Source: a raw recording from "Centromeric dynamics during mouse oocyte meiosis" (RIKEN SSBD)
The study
Confocal time-lapses of mouse oocytes, on SUMO, PIAS ligases, Sgo2 and PP2A at centromeres and on centromeric cohesion.

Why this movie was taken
It is one of several recordings of oocytes expressing mNeonGreen-PIAS(dn)-Rec8f-CENP-C, dominant-negative PIAS tethered to kinetochores through what is, by its name, a cleavable Rec8 fragment. The set also has oocytes with a version named non-cleavable (nc), presumably for comparison. Nobody chose this recording for what it shows; it may be uneventful. Left panel: green is mNeonGreen on the fusion, magenta is H2B-mCherry (chromosomes); maximum projection of 10 planes 2.6 µm apart, so depth is lost. Right panel: transmitted light, middle plane only. 0.119 µm per pixel, 30 µm field. 145 frames, about 5.58 min apart, 0 to 803.1 min; no clock is printed. The stage at the first frame is not recorded, and no treatment time is given. Seven frames are missing and black. Whole-field jumps are probably microscope re-centring. Smoothed, gamma 0.8, one fixed contrast per channel for this movie, so a weak channel can show mostly background; bleaching is uncorrected.

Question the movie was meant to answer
In an oocyte with this cleavable tether, where and when is the green fusion seen, and how do the chromosomes behave over the recording?

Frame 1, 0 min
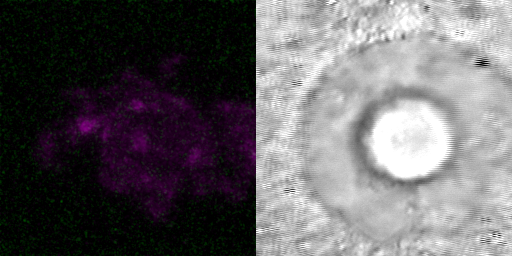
This is a fully grown mouse oocyte still in prophase I arrest. Its germinal vesicle is intact: transmitted light shows a smooth nuclear boundary against granular cytoplasm and one large, refractile nucleolus. H2B-mCherry marks uncondensed chromatin, spread as a dim, patchy cloud over and around the nucleolus and extending through the nucleus. Its few brighter spots are probably chromocentres, where pericentromeric heterochromatin clusters.

From other work, when Cdk1 activity rises the envelope breaks down, the chromatin condenses into bivalents and a spindle assembles. Rec8 cohesin holds each bivalent together. At anaphase I separase cuts Rec8 along the arms, while Sgo2 and PP2A protect it at centromeres, so sister chromatids stay paired until meiosis II.

The fusion should carry dominant-negative PIAS, a blocked SUMO ligase, to kinetochores through CENP-C. If the Rec8 fragment is a separase site, as its name implies, cutting it would release the PIAS part at anaphase. Whether mNeonGreen leaves with it depends on the order of the parts, which the name suggests but does not prove.

At present mNeonGreen shows only scattered speckle, with no centromeric foci. The fusion may be scarce, not yet made, or too dim at this contrast, so its absence is not established.

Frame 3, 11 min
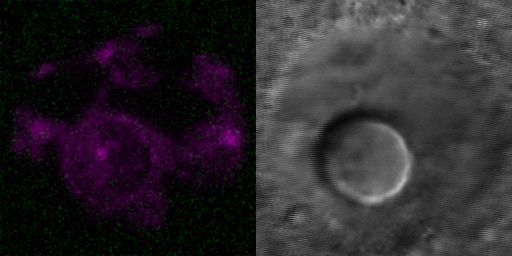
The oocyte is still held in prophase I: its nuclear boundary remains traceable and the nucleolus is a smooth, intact sphere about 10 µm across. H2B-mCherry now shows more clearly how the chromatin is arranged. A thin shell outlines the nucleolus, with a bright spot, probably a chromocentre, lying over it in projection, while other patches sit apart in the nucleoplasm. This resembles a surrounded-nucleolus configuration, at least in part. In other work, that arrangement accompanies transcriptional silencing and readiness to resume meiosis. The patches remain diffuse and show no separate bivalents, so chromosome condensation is not yet evident.

The nucleolus and chromatin hardly moved at first, then were displaced together within a single interval, and the distance between nucleolus and upper nuclear boundary grew. Re-centring and a new focal depth probably explain much of this, although nuclear rotation or nucleolar drift could contribute. mNeonGreen still forms no kinetochore foci, so loading of the fusion remains undetected.

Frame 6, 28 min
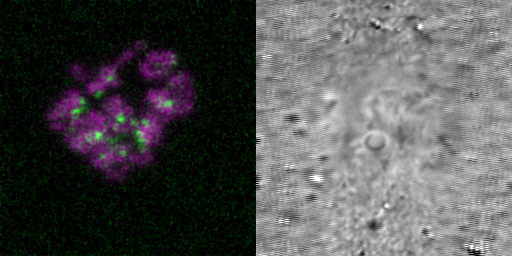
The oocyte has resumed meiosis: germinal vesicle breakdown falls between 11 and 22 min, and probably before 17 min. By 22 min the nuclear boundary and 10 µm nucleolus are gone, leaving granular texture and a 2–3 µm round body, perhaps a nucleolar remnant or a vesicle. At 17 min the transmitted image is dark, but no nucleolus or nuclear rim can be made out in it, and the H2B shell around the nucleolus has already collapsed into a filled mass.

The chromatin is condensing and gathering. Its span shrinks from about 27 to 17 µm, and H2B-mCherry brightens into lumpy bodies, probably emerging bivalents still too crowded to count.

mNeonGreen foci appear weakly at 22 min and are brighter and more numerous at 28 min, on or beside the chromatin bodies, as expected for CENP-C-directed loading at centromeres. Many cluster where the nucleolus lay, consistent with perinucleolar chromocentres. Envelope breakdown probably admitted a cytoplasmic pool of fusion; Cdk1-promoted CENP-C binding, ongoing synthesis or centromere compaction could also contribute.

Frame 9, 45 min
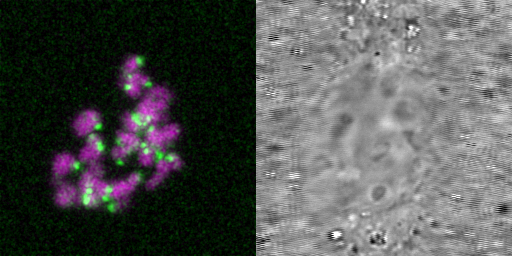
The oocyte is in early prometaphase I, and its chromatin is resolving into individual chromosomes. Between 28 and 45 min the lumpy mass breaks into compact, brighter H2B-mCherry bodies with dark gaps between them. These are probably bivalents, though several overlap and cannot be counted. The group stays about 15–18 µm across, so the rapid gathering after envelope breakdown has slowed while individual chromosomes keep compacting and rearranging.

mNeonGreen foci brighten steadily and sharpen from smudged clusters into discrete dots, many at the edges of chromatin bodies. Mouse chromosomes are telocentric, so this fits kinetochores at bivalent ends. Continued loading of the fusion and centromere compaction could both contribute. The fusion shows no sign of release, as expected if separase is still inactive.

The foci face various directions and no plate has formed, so biorientation is not evident. Transmitted light shows a smooth zone around the chromosomes, bordered in places by granular cytoplasm. This may be former nuclear space or an early spindle region, but microtubules are unlabelled.

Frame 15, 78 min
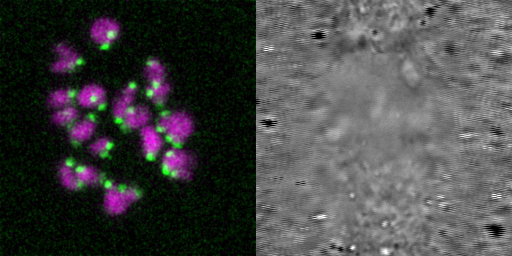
The bivalents are separating and moving outward, as expected in early prometaphase I. The chromosome group lengthens from about 18 to 23 µm. A crowded cluster still shares a knot of centromere foci at 50–56 min, then opens between 61 and 78 min into mostly separate bodies. Fewer than the expected 20 bivalents can be counted because some still overlap in projection.

Many mNeonGreen-marked centromeres now face the interior of the group, with H2B-labelled arms outward. In other mouse oocyte studies, a growing microtubule ball drives chromosome arms to its surface while kinetochores engage microtubules. That probably happens here: the smooth zone becomes more uniform, although microtubules are unlabelled and focal depth may differ.

One peripheral bivalent has foci at opposite ends around 56–61 min, then bends so both face inward, so that arrangement was not stable biorientation. No plate has formed. Centromeric fusion gains a little more brightness and levels off between about 60 and 78 min, the highest level so far. Loading may be slowing, but the brightest foci already saturate the display, so this is not established. Nothing suggests release.

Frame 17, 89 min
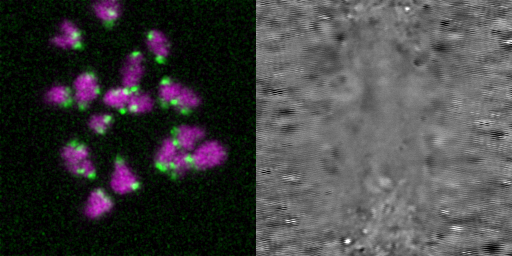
The bivalents continue to spread outward in prometaphase I. The group widens from about 17 to 21 µm and now spans at least 26 µm lengthwise, with its outermost bivalent reaching the edge of the field. The gap inside it enlarges as neighbours part: two overlapping bivalents at one end have become separate bodies by 89 min, although another few have crowded together on one flank. Such uneven, local movement fits microtubules, probably of an enlarging ball-like spindle, pushing arms and pulling kinetochores. The smooth zone also looks longer, though focal depth may contribute.

Centromere orientation remains mixed. Some bivalents keep their mNeonGreen foci facing inward, and one briefly has both foci at the same end at 84 min. Others, including one near the periphery, carry foci at opposite ends. These could be early attachments to both poles, but with no shared axis and no plate, stable biorientation is not shown. The fusion remains centromeric at similar brightness, with no sign of release.

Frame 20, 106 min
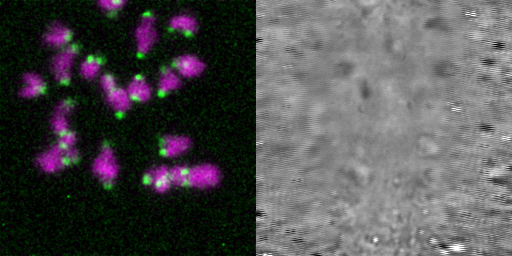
The bivalents are beginning to establish opposing attachments, and some now share an axis, though the oocyte remains in prometaphase I. One stays stretched from 95 to 106 min, with mNeonGreen-marked centromeres about 4.8 µm apart at opposite ends. A triangular bivalent on the far side of the gap straightens and lengthens, its foci parting from about 3.5 to 4.7 µm. Both lie roughly along the long axis of the smooth zone. Tension is the likely cause: kinetochores are probably pulled toward opposite poles while arm cohesion, with Rec8 presumably intact, resists. Tilting into the image plane could contribute.

Others lag. Bivalents on both flanks keep their paired foci facing inward, suggesting one-sided or lateral attachment. The group widens to about 23 µm as the flank cluster loosens and frees one bivalent, while the outermost bivalent at one end moves back among its neighbours. This may be early congression, but no plate has formed. The fusion remains centromeric, with no sign of release.

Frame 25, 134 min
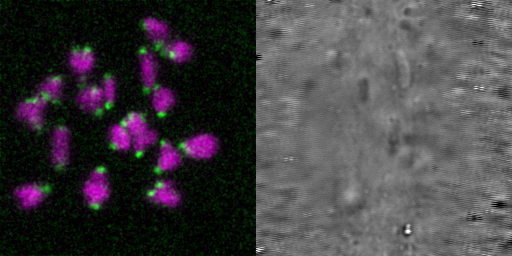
More bivalents are settling into opposing attachments along a shared axis, while others fill the interior of the group. This is prometaphase I with probable early congression. The two earliest stretched bivalents mostly keep their centromere foci about 4–4.5 µm apart. A flank bivalent that was tilted at 112 min straightens by 128 min, with foci nearly 5 µm apart, and two smaller central ones also align. Transmitted light outlines one stretched bivalent in the middle plane, weakening tilting as the explanation for its length. Kinetochore pulling against intact cohesion is more likely.

The central gap begins filling at 117 min, and by 134 min three bivalents crowd there. Yet the group remains about 24 µm wide, so this is redistribution, not overall compaction, and depth is unknown. Several peripheral bivalents still point both foci inward, suggesting unresolved or one-sided attachments.

No plate has formed. The fusion stays centromeric on paired homologs, but its foci have begun to dim, by roughly a quarter since their 78 min maximum. With homologs still joined, bleaching, turnover or depth explains this better than cleavage.

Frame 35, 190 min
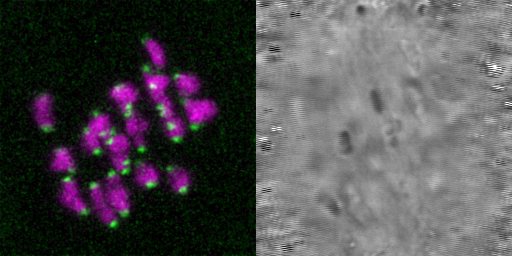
The oocyte is pulling its bivalents into a more ordered prometaphase I array. By 190 min, three neighbours at one edge lie almost parallel, with mNeonGreen-marked centromeres about 4.4–4.9 µm apart at opposite ends, and others share roughly that axis. Opposing kinetochore attachments under tension probably explain this. The common axis has tilted since 134 min, and rod-shaped bivalents in transmitted light tilt similarly, so the spindle or whole oocyte has probably turned.

Progress is uneven. Two bivalents are stranded outside the group at 151–162 min while the rest gather. One, with foci at opposite ends at 134 min, shows both facing inward by 173 min, then nears the group, suggesting that its earlier attachment was unstable. The other has paired foci at 162 min and a stretched form at 178 min, but stays apart.

The array is now a broad band running across the bivalent axis, perhaps approaching the prometaphase belt described in other mouse oocytes, but no tight plate has formed. The fusion remains centromeric, without visible release.

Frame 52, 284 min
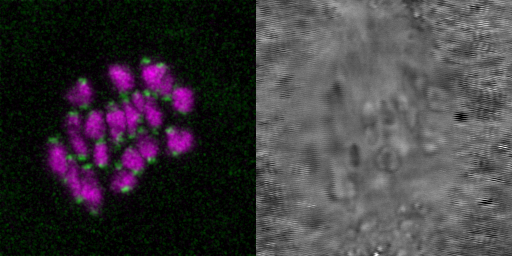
The oocyte is drawing its bivalents into a tighter array, as expected during prometaphase I congression, roughly 4.5 h after envelope breakdown. The bivalent stranded at one side regains close neighbours by 206 min, and the group shrinks from about 22 to 17–18 µm. Progress is uneven: a central gap persists through 245 min, the group crowds by about 257 min, and by 268 min many bivalents lie nearly parallel with mNeonGreen-marked centromeres at opposite ends. Balanced poleward pulling, helped by motors acting on the arms, probably explains this.

At 284 min the bivalents still form several rows rather than one line. They also look shorter, with some centromere pairs about 3 µm apart. A spindle tilted in depth could explain both, so a plate seen obliquely cannot be excluded; incomplete congression, further compaction or reduced tension are alternatives.

The centromere foci keep fading, to about half their 78 min brightness. Homologs remain paired, and an oocyte carrying the non-cleavable tether also loses about half its focus brightness before anaphase, so separase cleavage is unlikely; bleaching, turnover or focal depth are likelier causes.

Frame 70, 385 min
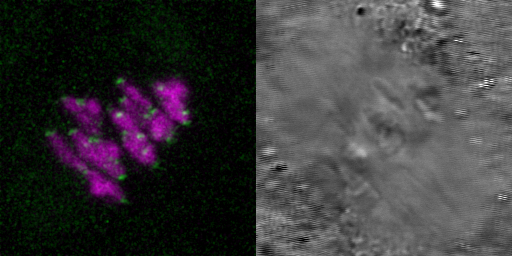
The oocyte has most of its bivalents under tension along one shared axis, about 6 h after envelope breakdown, and is still in meiosis I before anaphase. At 301–318 min the bivalents remain short and staggered, and one lies outside the group. The main change comes between 318 and 351 min, when they become more parallel. By 385 min no bivalent stands apart on that side, and several are visibly elongated, with mNeonGreen-marked centromeres about 5–6 µm apart at opposite ends.

The bivalents' common axis has turned by about 20° since 284 min, much of it by 301 min, and the smooth zone now extends along a similar diagonal, so the spindle or whole oocyte has probably rotated. Rotation that brought the spindle flatter into view would lengthen the bivalents in projection, supporting the earlier suggestion of a tilted array at 284 min. Stronger poleward pulling against intact Rec8 cohesion could add real stretch.

Some foci still lie inside the staggered band, so a tight plate is not established. The fusion stays centromeric, though faint, and homologs show no separation, giving no sign of separase activity.

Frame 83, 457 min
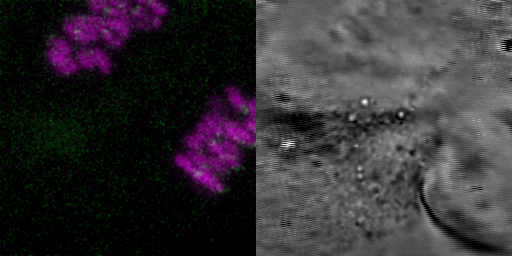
The oocyte enters anaphase I between 446 and 452 min, a little over 7 h after envelope breakdown. Until 441 min the bivalents stay staggered. By 446 min they form a fuller band of mostly parallel bivalents with many centromeres along both faces, probably the last alignment before the checkpoint releases. At 452 min the array has lengthened along the bivalent axis from about 11 to 15 µm and broken into shorter bodies with gaps, as homologs begin to part. By 457 min H2B-mCherry marks two groups roughly 18 µm apart. Anaphase-promoting complex activity has probably freed separase to cut arm Rec8, letting spindle forces pull homologs apart. One group lies within a rounded, sharply bordered area, perhaps the forming polar body; both groups are clipped by the field edge.

Centromeric mNeonGreen, already fading slowly, dips by about a third as the homologs part, leaving faint foci. Separase cutting the tether could cause this, but H2B-mCherry dims at the same moment, the field shifts, and two oocytes carrying the non-cleavable tether show a similar dip at this step. Chromosome movement in depth is therefore at least as likely. The diffuse patch nearby cannot be identified as released fusion, since similar haze was present earlier.

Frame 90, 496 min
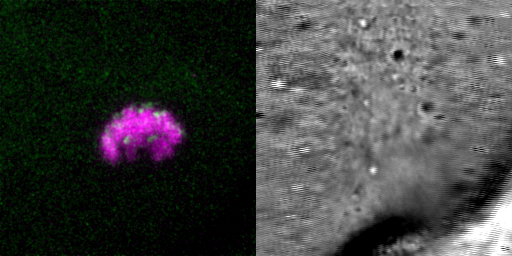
The oocyte moves from anaphase I toward telophase I. Homolog groups part quickly from about 18 to at least 25 µm by 463 min, one lying inside the rounded, sharply bordered area. That supports polar body extrusion, although the group has left view by 468 min and completed cytokinesis is not shown.

The set that stays in view, probably the oocyte's own, tightens from a loose group about 13 µm long at 468 min into a 9–10 µm crescent by 491 min. Its H2B-mCherry brightens, fitting chromosomes crowding together at a pole. Many mNeonGreen foci line the convex side, away from the cortex, while arms trail toward the smooth zone, a likely spindle midzone remnant. Kinetochores probably led the poleward movement.

The brightest foci are faintest at 463 min, return to nearly their 446 min brightness by about 474 min and match or slightly exceed it at 496 min. The anaphase dip was therefore brief, with no lasting clearance of fusion from these centromeres. Depth, crowding of centromeres or new loading after separase inactivation could explain the recovery. Dimmer foci recover less, so partial release by separase remains possible but unproven.

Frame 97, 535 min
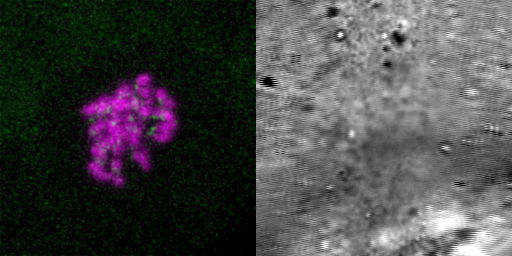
The oocyte is probably passing from telophase I into prometaphase II, without its chromosomes decondensing into a nucleus. The retained set stays a compact crescent until 513 min, then opens between 513 and 535 min from about 10 × 7 to 11 × 13 µm. H2B-mCherry resolves small, condensed bodies with gaps, probably dyads released from polar crowding as a new spindle starts to form. In other mouse oocytes, Cdk1 activity rises again after meiosis I without an interphase. A crescent turning toward face-on view could explain part of the widening, and the changed cell edge suggests reorientation or refocusing.

Centromeric mNeonGreen becomes clearer by 508–513 min, lining the crescent's convex side, then scatters through the group as it opens. This supports incomplete loss at anaphase or renewed loading, rather than lasting depletion; the later dimming may simply reflect dispersal. Sister pairs are not resolved, so centromeric cohesion cannot be judged. The smooth midzone also fades, consistent with spindle remodelling or a new focal depth.

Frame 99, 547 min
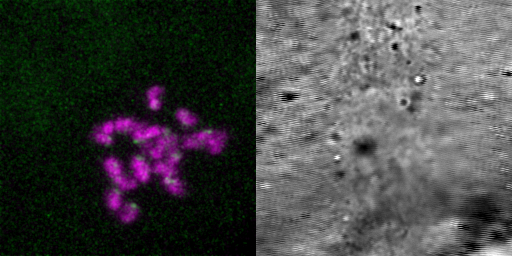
The retained chromosomes are dispersing, which makes the entry into prometaphase II more convincing. The group grows mainly in length, from about 10 × 14 µm at 535 min to 11 × 17 µm at 541 min, then loosens without much further growth by 547 min. H2B-mCherry resolves compact bodies roughly 2–3 µm long, probably dyads, with several isolated at the edge and others still overlapping in the middle. Real gaps open between bodies and some stand clear of the group, so turning of the crescent cannot explain the change alone. New microtubules probably push arms outward while kinetochores are captured, as suggested for prometaphase I, but the spindle is unlabelled.

mNeonGreen foci remain at centromeres, and several peripheral dyads carry theirs at the inward-facing end. One has two foci under 1 µm apart at the same end, consistent with sister centromeres still held together. Crowding and projection prevent judging cohesion across the set. The foci persist on dispersed dyads, so centromere clustering is not needed to see them, but retained and newly loaded fusion remain indistinguishable. No plate has formed.

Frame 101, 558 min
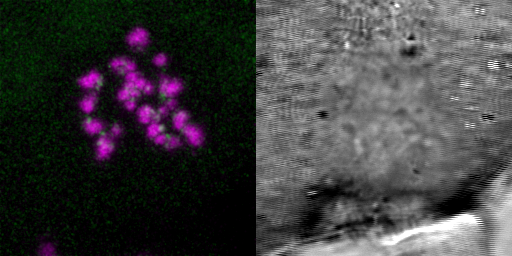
The oocyte keeps spreading its retained chromosomes in prometaphase II, but by rearranging them more than by widening the group, which stays about 15–16 µm across. By 558 min the crowded middle has partly opened into separate H2B-mCherry bodies, with a row of probable dyads along one flank facing a looser cluster across a gap. Some dyads still overlap and cannot be counted. Transmitted light now shows a smooth, rounded zone largely coinciding with the group, probably an early meiosis II spindle, although microtubules are unlabelled and focus has shifted.

mNeonGreen foci persist, and several flank dyads carry theirs toward the group's interior, fitting kinetochores drawn inward while arms are pushed out. One has two foci about 0.7 µm apart, again compatible with cohesive sister centromeres. No plate has formed.

A patch of H2B-labelled chromatin enters view near the cell border, about 13 µm from the retained group. This is probably the edge of the polar-body set, brought in by the field shift, but a stray dyad cannot be excluded.

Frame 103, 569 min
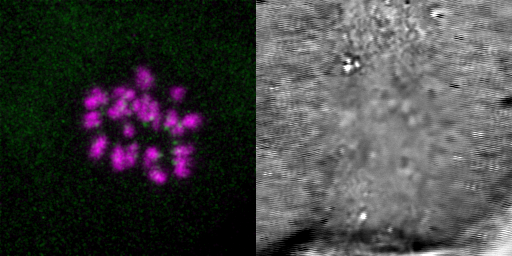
The oocyte is rearranging its retained dyads around a central gap in prometaphase II. The crowded cluster loosens at 563 min, when two small groups become distinct near its cortical end. By 569 min the H2B-mCherry bodies form an irregular ring, about 14 µm across in both directions. Outward spreading has therefore stopped, and the elongated group has rounded up slightly. A ball-like spindle pushing arms to its surface while holding kinetochores could produce this, as could a spindle seen partly end-on. No plate has formed.

Faint mNeonGreen foci face the ring's interior on several dyads, most clearly at 563 min, supporting kinetochores drawn inward. One small, round body lies inside the gap. It may be a dyad viewed end-on, but a separated chromatid cannot be excluded, and overlaps still prevent a reliable count.

The chromatin patch near the cell border has left view as the field shifted, so its identity remains unresolved.

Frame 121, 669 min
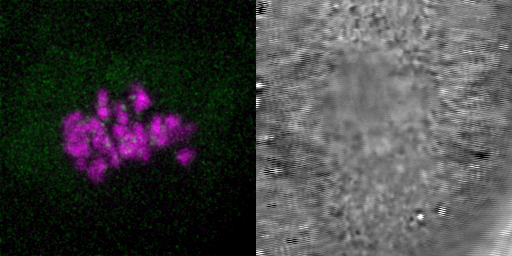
The oocyte is gathering its dyads from a ring into a broad band, probably congression during prometaphase II. The central gap persists at 586 min, narrows by 602 min and is largely occupied by 619 min, when several rod-like H2B-mCherry bodies lie nearly parallel. By 669 min the main mass is about 9–10 µm deep and 15 µm long. It crosses the long axis of the smooth zone, so a forming MII plate is plausible, although a turning spindle could also flatten the ring in projection.

Alignment is unstable. Bodies project beyond one side of the band at 625–630 min and again at 653 min, and another stands out on the opposite side at 658 min. By 669 min the farthest one is no longer isolated, while a small body lies apart near one end of the band. These could be dyads changing attachment; separated chromatids cannot be excluded.

mNeonGreen foci remain faint, many within the band between H2B bodies. This fits dyads held near the equator by their centromeres, but sister pairs are too crowded to judge cohesion. No tight plate or anaphase II is visible.

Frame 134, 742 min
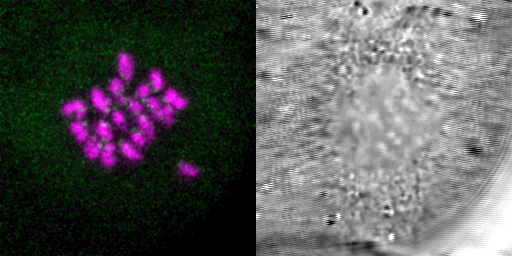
The oocyte has not tightened the band of dyads it formed by 669 min, so it remains in prometaphase II or at an unsteady MII plate. The array's depth rises modestly from about 10 to 12 µm at 680 min, then fluctuates between about 10 and 12 µm, with gaps between bodies; it is 11 µm deep at 742 min. A spindle turning in view could account for much of this, so the widening alone does not show lost attachments.

The stronger sign of instability is chromosomes leaving the group. Single H2B-mCherry bodies stand apart on one side at 680–686 min, near the other side at 692–703 min, on the first side again at 714–725 min and toward the cortex from 736 min, with none clearly apart at 708 and 731 min. At 742 min the last lies about 7 µm, centre to centre, from its nearest neighbour. These may be dyads losing and regaining attachments; their identity cannot be followed, and a single chromatid is possible.

By 742 min roughly 20 bodies are resolved, near the expected 20 dyads, which argues against wholesale sister separation, though overlaps remain. Faint mNeonGreen foci persist between bodies, many toward the interior, so some fusion remains centromeric. No anaphase II is visible.

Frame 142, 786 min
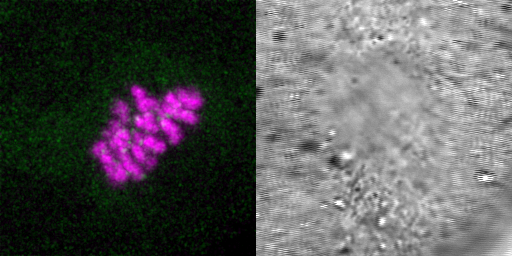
The oocyte is regathering its dyads into a band, probably a second attempt at congression in meiosis II. The array narrows from about 11 µm at 742 min to 10 µm at 764 min and 9 µm at 786 min, while staying about 15 µm long. Many H2B-mCherry bodies now lie nearly parallel across it. Capture of outliers supports real congression, though a turning spindle could contribute to the narrowing.

The dyad-like body toward the cortex appears to return, its centre-to-centre distance from its neighbours shrinking from about 7 µm at 742 min over the next two intervals before it rejoins by 764 min. Meanwhile, another emerges on the opposite side at 747–758 min and is also gone by 764 min. A third excursion at 770–775 min ends by 786 min. These opposite departures fit attachments being lost and corrected, but single chromatids remain possible.

mNeonGreen foci persist faintly, mostly inside the band, so some fusion remains centromeric. Sister cohesion is still unresolved, and anaphase II has not begun. Metaphase II arrest is possible, but a stable plate is not yet shown.

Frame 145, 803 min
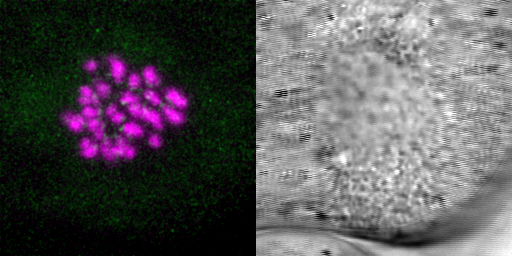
The oocyte's band of dyads opens again, from about 9 to 13 µm deep in 17 min while staying about 15 µm long, making a loose disc of H2B-mCherry bodies. Bodies spread apart progressively across the whole array, several look rounder, and darker spots now speckle a rounded smooth zone in the middle plane. A turning spindle, with its plate tipping toward face-on, would explain this well; real loss of alignment remains possible. No single body strays far from the group, unlike the earlier excursions, so the opening by itself is weak evidence for attachment errors.

About 20 or slightly more bodies are distinguishable, again arguing against wholesale sister separation; a few small ones could be dyads seen end-on or single chromatids. Faint mNeonGreen foci persist between them, so the fusion was not lastingly cleared from centromeres, whether retained or reloaded. The recording ends without anaphase II, consistent with late prometaphase II or metaphase II arrest, but neither a stable plate nor tether cleavage is established.

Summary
Over 13 h the oocyte leaves prophase I, completes chromosome segregation in meiosis I and enters meiosis II. The germinal vesicle breaks down between 11 and 22 min, probably by 17 min; chromatin condenses into bivalents and centromeric mNeonGreen appears from 22 min. The bivalents spread until about 90 min, many with centromeres inward, as expected if a microtubule ball pushes arms out and draws kinetochores in. From 95 min some stretch between opposed centromeres, probably pulled against intact Rec8 cohesion. Congression is slow and uneven: by 385 min most bivalents share an axis but remain staggered.

Homologs begin to separate between 446 and 452 min, implying separase activation, and are well apart by 457 min. One group moves into a probable polar body; the other tightens into a crescent by 491 min. Without visible decondensation, its probable dyads disperse from 513 min and ring a gap by 569 min. They form bands around 669 and 786 min; the first loosens modestly and the second opens clearly. No anaphase II is seen by 803 min.

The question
The movie answers partly. Chromosome behaviour is clear: prometaphase I (89 min), a stretched but staggered array (385 min), homolog separation (452–457 min), and dispersed dyads without a proven stable metaphase II plate (558, 803 min).

The fusion is undetected at centromeres before envelope breakdown, appears there from 22 min and is brightest at about 60–78 min. It then fades steadily, to about half by 284 min and roughly a quarter by 446 min; an oocyte with the non-cleavable tether also fades before anaphase, so bleaching or turnover is likely. At anaphase I it dips by about a third more, as cleavage predicts, but non-cleavable oocytes dip similarly. The brightest foci are nearly back by 474 min, and faint foci persist to 803 min. Cleavage is therefore not shown; partial release hidden by crowding or reloading remains possible. Domain order and a quantified comparison in 3D are needed; PIAS effects cannot be judged without untethered or ligase-active controls.

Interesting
First, anaphase I begins about 10 min after a still staggered array (441 min), with a more even band in between (446 min). The checkpoint may tolerate imperfect alignment, since a few misaligned bivalents elicit only a weak response in mouse oocytes [PMC3898714], or tethered PIAS may weaken it. Staggering is moderately certain, given projection. Mad2 imaging, alignment scored in 3D and a ligase-unblocked tether would test this.

Second, bivalents (151–162 min) and later dyad-like bodies (680–775 min) stray and often return. Attachments may be repeatedly corrected, or SUMO inhibition may impair congression. I am fairly sure of the excursions, unsure of cause; bodies also stray in meiosis II in a non-cleavable oocyte, and spindle turning explains some band widening. Tubulin labelling, 3D kinetochore tracking and Aurora inhibition could distinguish these.

Third, faint centromere foci coexist with diffuse cytoplasmic mNeonGreen that rises through meiosis II (558, 803 min). This could be a released or newly made pool that reloads centromeres. A non-cleavable oocyte shows a similar rise, which favours new synthesis or autofluorescence over release, but confidence is low. Photobleaching or photoconversion before anaphase, with uninjected controls, would test it.

